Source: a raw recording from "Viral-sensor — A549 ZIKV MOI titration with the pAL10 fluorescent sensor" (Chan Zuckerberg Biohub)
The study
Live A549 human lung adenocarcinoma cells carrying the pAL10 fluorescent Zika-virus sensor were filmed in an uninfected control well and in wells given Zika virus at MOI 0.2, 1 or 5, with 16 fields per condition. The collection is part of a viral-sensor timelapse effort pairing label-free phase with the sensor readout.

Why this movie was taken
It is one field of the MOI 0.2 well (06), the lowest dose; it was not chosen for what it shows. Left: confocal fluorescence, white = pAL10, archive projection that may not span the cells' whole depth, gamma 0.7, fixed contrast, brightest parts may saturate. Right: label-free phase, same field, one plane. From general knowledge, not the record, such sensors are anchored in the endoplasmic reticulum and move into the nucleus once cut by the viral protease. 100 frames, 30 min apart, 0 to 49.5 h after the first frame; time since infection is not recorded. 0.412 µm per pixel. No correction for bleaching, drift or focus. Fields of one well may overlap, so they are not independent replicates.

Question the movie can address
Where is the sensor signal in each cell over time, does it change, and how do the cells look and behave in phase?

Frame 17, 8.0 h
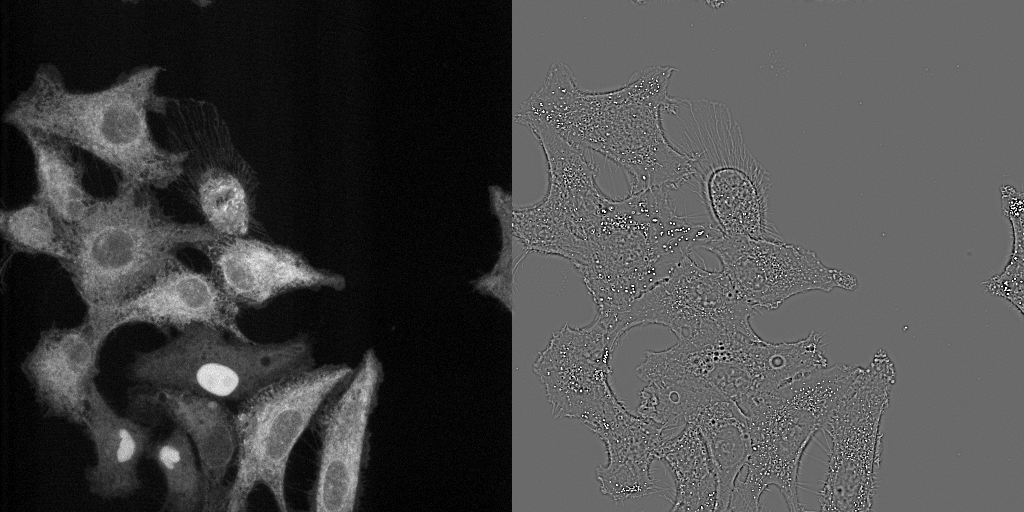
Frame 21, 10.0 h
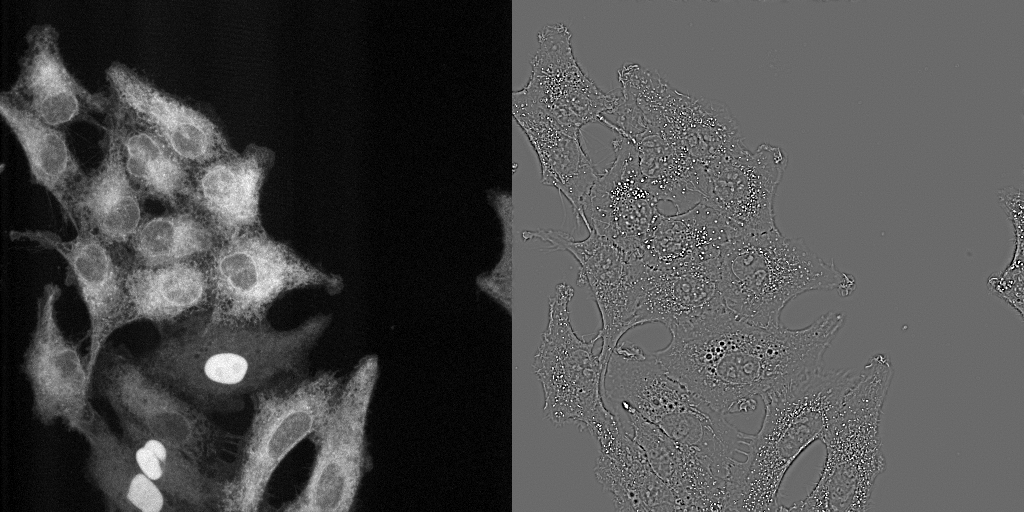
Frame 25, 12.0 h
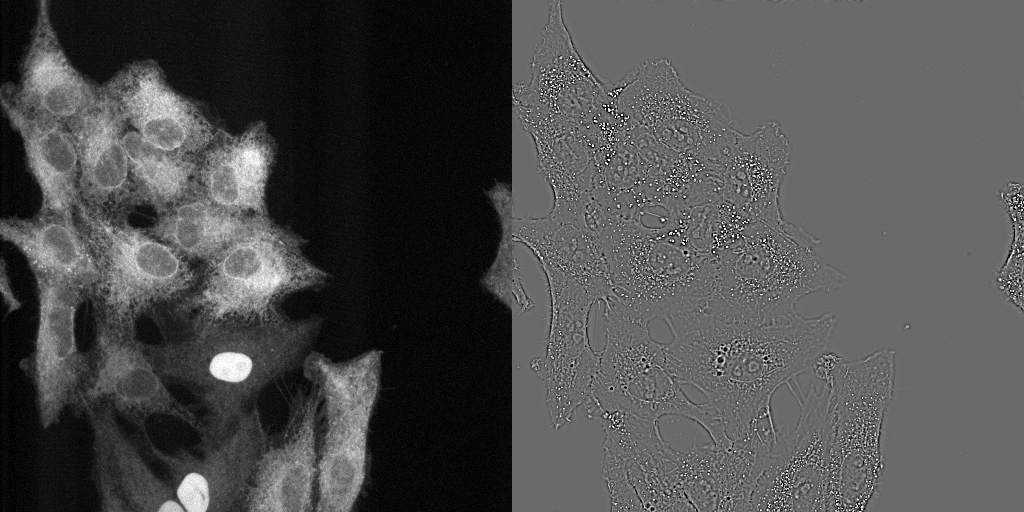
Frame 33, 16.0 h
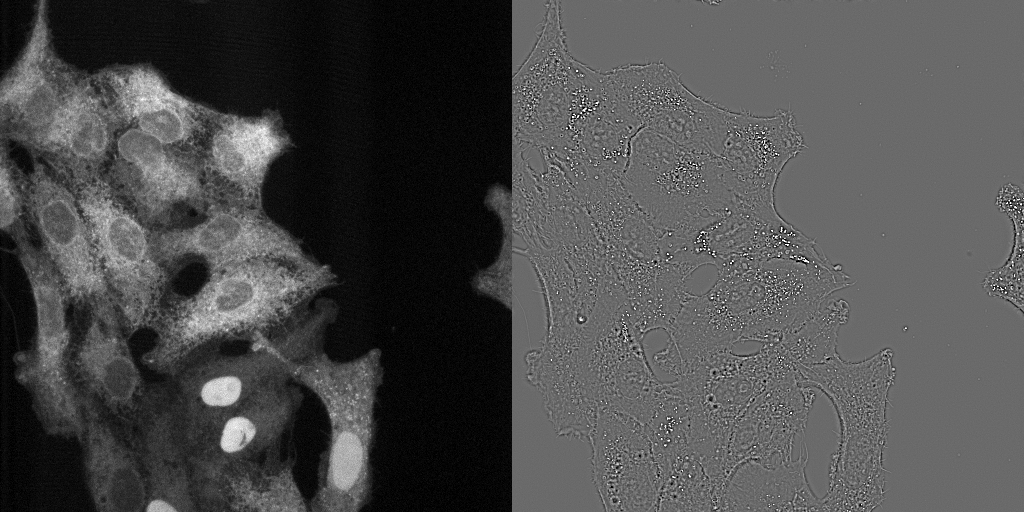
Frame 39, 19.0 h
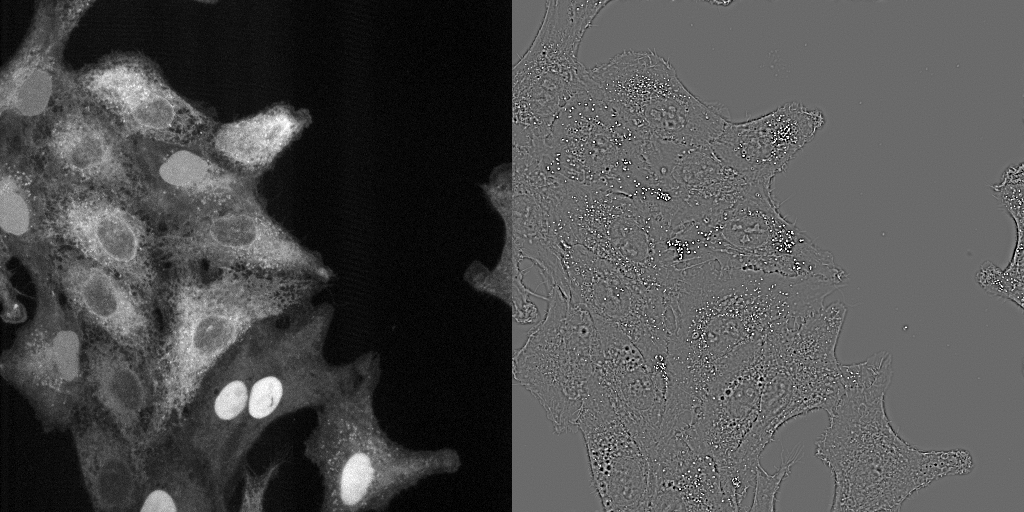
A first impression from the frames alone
Switched cells seem to stop cycling unless they divide soon or were late in the cycle when they switched. Seen: the two founder daughters born at 7.5-8 h show no further division through 49.5 h, and the upper founder shows none in the whole movie. Both become very broad and flat. The early upper-middle and upper-left switchers show no division after 17-19 h while followed. Many unswitched neighbours divide meanwhile. In contrast, the central cell divides about 1-3 h after switching, the elongated cell about 3-4 h after, and the lower-right cell about 10 h after. Inference: cells already committed to mitosis may complete it, while others arrest. The notes stress that switched cells can divide, but the long absence of division in these lineages may be equally informative. Contact-limited growth, or chance in a few cells, could also explain it.

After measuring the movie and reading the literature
Do sensor-switched Zika cells stop dividing? Unproven
In two fields, five cells divided within about eleven hours of their Zika sensor moving to the nucleus and none was seen to divide later, but unswitched neighbours in the heavily infected field divided so rarely that a virus-caused stop is not shown.

The test that the claim needs did not support it. Switched cells should divide less than unswitched cells of the same field and time. In the MOI 5 field, over frames 55-100, roughly 13 unswitched cells divided only twice in about 290 cell-hours by eye. At that rate about one division is expected in the 145 late switched cell-hours there, and about 1.7 with the main movie added. None was seen, which chance gives about one time in five. Age matching and the remaining fields were not tested.

The events themselves are real. Three of three followed founder-lineage cells, the upper founder and two daughters of the lower founder, show no division to the end. One daughter is off the edge for about 3 h. The lower founder, however, divided at frames 15-17 while already nuclear-bright. Three other switched cells in the main movie divide about 3, 4.5 and 11 h after switching, and two clear cases occur at MOI 5, at frames 31-33 and 49-51. Beyond 12 h, 0 divisions were seen in 20 non-founder track fragments, about 180 cell-hours. At least six unswitched divisions occur in the second half of the main movie.

The founders should be set aside. They are nuclear at frame 1, whereas in the MOI 5 field sustained switching begins about 11-16 h into filming. Their nucleus-to-cytoplasm ratio is nearly flat while many new switchers climb, and their cytoplasm is smooth while new switchers have puncta. I infer, at about 65%, that their sensor was cleaved or mis-anchored for another reason. Against this, no such cell was seen in the single uninfected field opened, and some MOI 5 tracks are flat or falling too.

Commitment to mitosis at switching is too narrow as a rule, since delays reach 7-11 h, although a cell in S phase could still account for them. Lower proliferation and faulty mitosis in Zika-infected cells are known, most closely in neural progenitors (PMC5180086; also). What is left as new is only the delay from switching to division in five A549 cells. The record reports nothing on division.

Seen: which cells divided and when. Untested: whether each cell was infected, its cycle phase, and the cause. Projection and gamma cannot erase a division in a nuclear-bright cell, but off-field moves and unviewed frames in the main movie could hide one. Verdict: observation confirmed; an infection-linked arrest cannot be told from slow division in a small sample.

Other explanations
1. Infection slows or blocks the cycle after a window of ~10 h (about 25%). For: 0 late divisions in 20 fragments, two doses; Zika lowers proliferation in neural progenitors. Against: matched unswitched rate also low; zero not significant.
2. Well-wide slowing (interferon, density, medium, light), both classes (about 40%, overlaps the best reading). For: 2 unswitched divisions in ~290 cell-h in MOI 5. Against: at least 6 unswitched divisions late in main.
3. Only cells already committed to mitosis at switching finish it (about 15%). For: 3 and 4.5 h delays. Against: ~11 h delay in main, and a MOI 5 cell with a grey nucleus from about f31-36 that loses its envelope at f49 (~7-9 h). Late S phase at switching would still allow these.
4. Missed divisions (about 5% for founders, about 10% for main switchers, because not every late frame was viewed and cells leave the field).
5. Density arrest of founders: weak, they sit at an open edge and neighbours divide.

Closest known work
Nearest: PMC5180086 (opened at passages). Zika-infected human neural progenitors: Ki-67+ cells about halved, less thymidine incorporation, live imaging of abnormal mitoses from 24 to 72 h. Same: infected cultures proliferate less while some cells still enter mitosis. Differs: neural progenitors, culture-level measures, no sensor clock per cell. Left as new: only the delay from sensor switching to division in 5 A549 cells.
PMC5303270 (opened at passages): extra centriolar foci and multipolar spindles in Zika-infected HeLa; refers to earlier cell-cycle impairment. Differs: stained cells in the passages read, no timing.
PMC9640912 (opened at passages): ER-anchored nuclear-moving reporter, dengue in U2OS, nuclear signal from ~8 h and rising, no rise in mock. Supports the point that a flat ratio is atypical. Division not in passages returned.
PMC8691090 (abstract only): Zika in A549, cites cell-cycle arrest as helping viral replication.
PMC12336820 (abstract only): protease-activity reporter.

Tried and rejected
Phase-texture mitosis detector: 99 events in main, mostly granules and debris, rejected; divisions counted by eye. Loose bright-nucleus detection gave 2 false tracks in the control; strict nucleus/ring >=3 gives 0 there. First tracking run returned no output. Textbook doubling time (~25 h, ~5 late divisions expected, zero would look significant) rejected as comparator because the same-field unswitched rate is lower. Not run: segmentation of unswitched cells, age matching, search of the other uninfected fields for nuclear-bright cells.
Could display processing have made it? Projection, gamma and saturation cannot create or erase a full division in a nuclear-bright cell, which shows envelope loss and two daughters, but projection can blur overlapping cells, 30-min steps and off-field moves can hide events, and saturation makes the highest nucleus/cytoplasm ratios underestimates. The flat founder ratio is below full saturation on average (grey ~170-220).

